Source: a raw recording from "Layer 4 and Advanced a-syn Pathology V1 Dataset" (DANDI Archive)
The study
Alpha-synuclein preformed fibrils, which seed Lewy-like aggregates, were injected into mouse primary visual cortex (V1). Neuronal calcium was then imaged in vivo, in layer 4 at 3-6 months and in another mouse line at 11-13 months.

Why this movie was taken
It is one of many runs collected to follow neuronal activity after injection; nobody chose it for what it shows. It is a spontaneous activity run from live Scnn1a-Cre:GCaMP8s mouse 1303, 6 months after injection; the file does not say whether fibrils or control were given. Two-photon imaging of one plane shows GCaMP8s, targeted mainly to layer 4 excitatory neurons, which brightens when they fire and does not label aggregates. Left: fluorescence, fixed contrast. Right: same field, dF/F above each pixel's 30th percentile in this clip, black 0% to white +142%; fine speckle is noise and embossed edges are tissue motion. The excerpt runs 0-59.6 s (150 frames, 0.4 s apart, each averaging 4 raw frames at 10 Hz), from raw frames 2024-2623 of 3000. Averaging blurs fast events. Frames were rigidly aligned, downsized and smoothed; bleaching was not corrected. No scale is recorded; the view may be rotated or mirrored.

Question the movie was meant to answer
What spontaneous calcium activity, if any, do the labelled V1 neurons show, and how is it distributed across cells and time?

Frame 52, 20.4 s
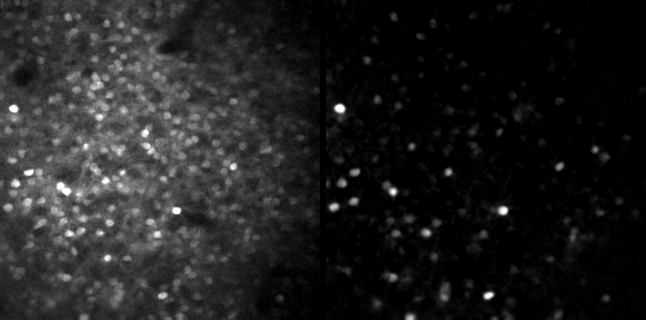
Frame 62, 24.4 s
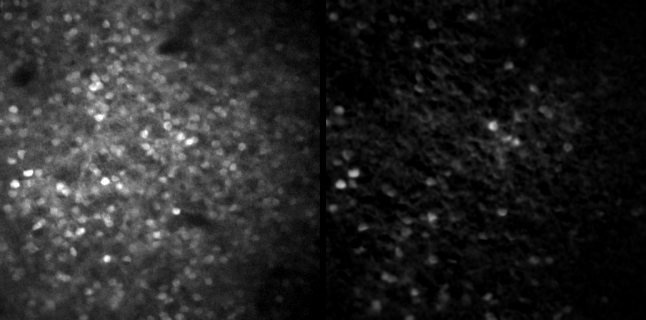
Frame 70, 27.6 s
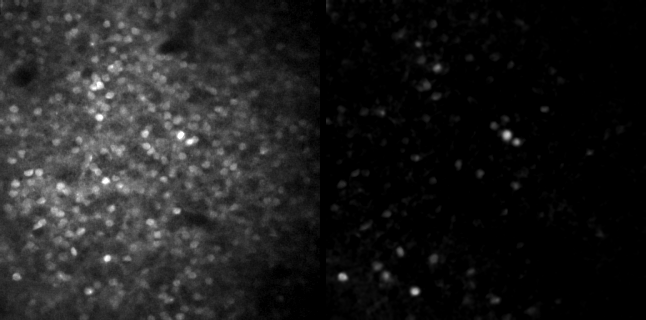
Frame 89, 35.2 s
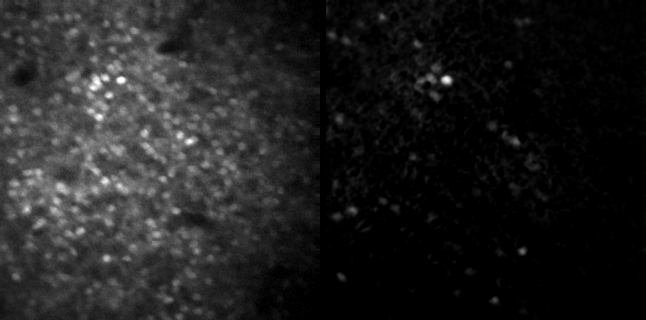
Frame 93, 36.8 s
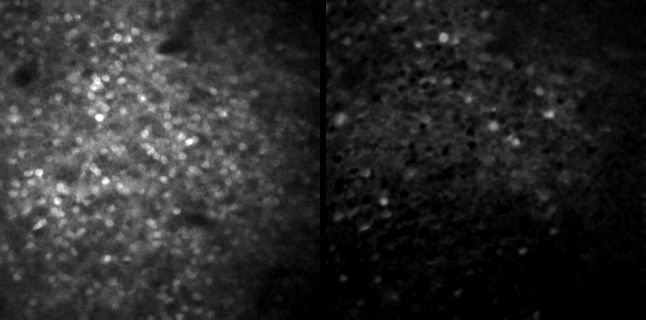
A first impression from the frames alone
Part of the active set of 18-22 s appears to return about 32 s later, at 52-58 s. Seen: at 18.4-22.0 s the touching pair, the central soma, a small soma above the pair, one below the central vessel and a near-edge soma are raised. At 52.4-57.6 s somata at apparently the same positions are raised together again, while other leaders of the first phase, such as the soma by the central vessel and the far-side cell, stay low. The phase at 45-48 s uses a different mix. The notes treat these as separate episodes and do not link the two sets. Inference: a recurring ensemble with shared input or preferential coupling. Established: spontaneous cortical activity often reuses groups of cells. A serious alternative is a return to the same depth, because the tissue shifts at 52.4 s, and the match is by eye from contact sheets.

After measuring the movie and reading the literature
Some of the same neurons light up again
In a one-minute recording from mouse visual cortex, 15 of the 38 nerve cells clearly lit at 18-22 seconds were lit again at 52-58 seconds, against about 2 expected if the two sets were independent, but this is one repeat in one clip and a partial return to the same focal depth is not excluded.

What could not be settled comes first. No z-stack, vessel dye or behaviour accompanies the clip, only one repeat fits into its 60 s, and regressing out a depth proxy left the similarity of the two epochs at or barely above its null.

The reader saw by eye that some neurons bright at 18-22 s are bright again at 52-58 s. Measured on 507 segmented cell bodies, this is there: 38 cells exceed 0.3 dF/F in the first epoch, 23 in the second and 15 in both, where independence predicts 1.7. So 23 of 38 do not return, among them the named leaders by the vessel and on the far side. The second phase is not a fresh event: its cells climb from about 46 s, and the pattern is largely in place by 49-52 s; 12-16 s does not match.

Is it more than chance? With the first epoch fixed and the second searched for, p is 0.003. With both free, p is 0.044 for active cells and 0.156 for all. Two of five other movies, from mice 1004 and 1420, pass this stricter test; three fail, including both other runs of this mouse.

The serious rival is focal depth. Cells and tissue without transients also look alike in the two epochs and different between them, a function of that slow component explains a median 71% of the recurring cells' variance, and it persists in the strictest mask. The field alternates between two states, with 36 cells running opposite. All this could come from depth, or from activity leaking into an activity-based proxy. Against depth as the whole cause, 9 of 15 recurring cells jump within 0.8 s in both phases while the proxy moves less than 15% of its range; under a tight 7% limit this is 4 of 15 in both and 11 of 15 in the second phase. Neighbours barely change (median 0.014), dimming neighbours are not in excess, and somata are reported to change little over a few micrometres. Onset order is too uncertain to help.

My reading, as inference, is that a second slow active phase re-engages part of an earlier cell set. What drives it, and whether these cells are preferentially coupled, was not tested; a dedicated ensemble is not shown. Recurring spontaneous ensembles in mouse visual cortex are established. What is left is a layer 4-targeted example, in a mouse whose treatment is not stated and without a findable source paper.

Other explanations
1. Return to the same focal depth creating or boosting the match (about 20% as main cause; some contribution likely). For: silent structure also matches A to E (residual r 0.32) and not the middle (-0.48, -0.26); silent cells give A-E 0.35. A function of its first component accounts for a median 71% of variance in recurring cells. After removing 1, 3 or 5 components A-E r is only at or slightly above null 95% (-0.18 vs -0.18; -0.41 vs -0.42; -0.12 vs -0.22). In the strictest mask the A-middle contrast stays at -0.53 and the component still tracks (r 0.90). 36 cells run opposite to the component, 3 strongly, so the field alternates between two states, as two depths would also give. Mice 1004 and 1420 show the same silent match (0.39, 0.18). Against: jumps while the proxy is nearly still; A-E structural match fades to 0.11 away from active cells, so the proxy may be leaked activity; no clear A/E vessel signature (low sensitivity). Onset order does not decide: rho -0.14 (n=15, p=0.61), 0.31 (n=29, p=0.10), and onset by proxy level 0.35 (p=0.06), the last leaning to depth.
2. Chance overlap of long plateaus in 60 s (about 20%). For: p up to 0.156 with both windows free; median half-maximum run 4.8 s. Against: p=0.003 with A fixed, although A was picked by eye.
3. Projection, averaging, excerpting, display (<3% as cause). It is one plane, no projection. Averaging 4 frames blurs events but cannot select the same cells twice. The 60 s excerpt can make one repeat look special and prevents counting others. Neuropil factor 0-1 changes nothing; mean F falls about 3%; some somata clip in the 8-bit export, altering amplitude only.
4. Fibril-specific hypersynchrony: untestable, treatment not stated.

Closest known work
Nearest: PMC8376248 (opened in passages), Long-term stability of cortical ensembles. Same: repeated coactive sets in spontaneous activity of mouse visual cortex, judged against circular-shift surrogates. Differs: layer 2/3, 5-min sessions, frame-level coactivity, followed for weeks. Left as new: only a layer 4-targeted example with plateaus of several seconds, in a synuclein-study mouse of unknown treatment, seen to repeat once.
PMC8643497 (opened in passages): fibril-seeded mice, S1 layer 2/3; more spontaneous activity and higher whisking-associated correlation, no difference when stationary. No returning cell set in the passages read.
PMC7318612 (opened in passages): z-motion correction in V1; states that ~10 um somata change relatively little over a few um, and that a vessel dye is a good depth marker; none is available here.
PMC6737089 (not opened, abstract): avalanches in layer 4 and 2/3 of auditory cortex; not a returning set.

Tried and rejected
Same cells in other runs of mouse 1303: fields do not match. Depth from dark vessels: no clear signature, low sensitivity. In-plane shift history from borders: not recoverable. Regressing out silent structure: inconclusive. Onset order as evidence against depth: rejected, order too uncertain. Neuropil over-subtraction as cause: rejected. Sliding between stacked neighbours: no excess. Replayed sequence: not supported. The first field-matching script failed on an argument and was rewritten.

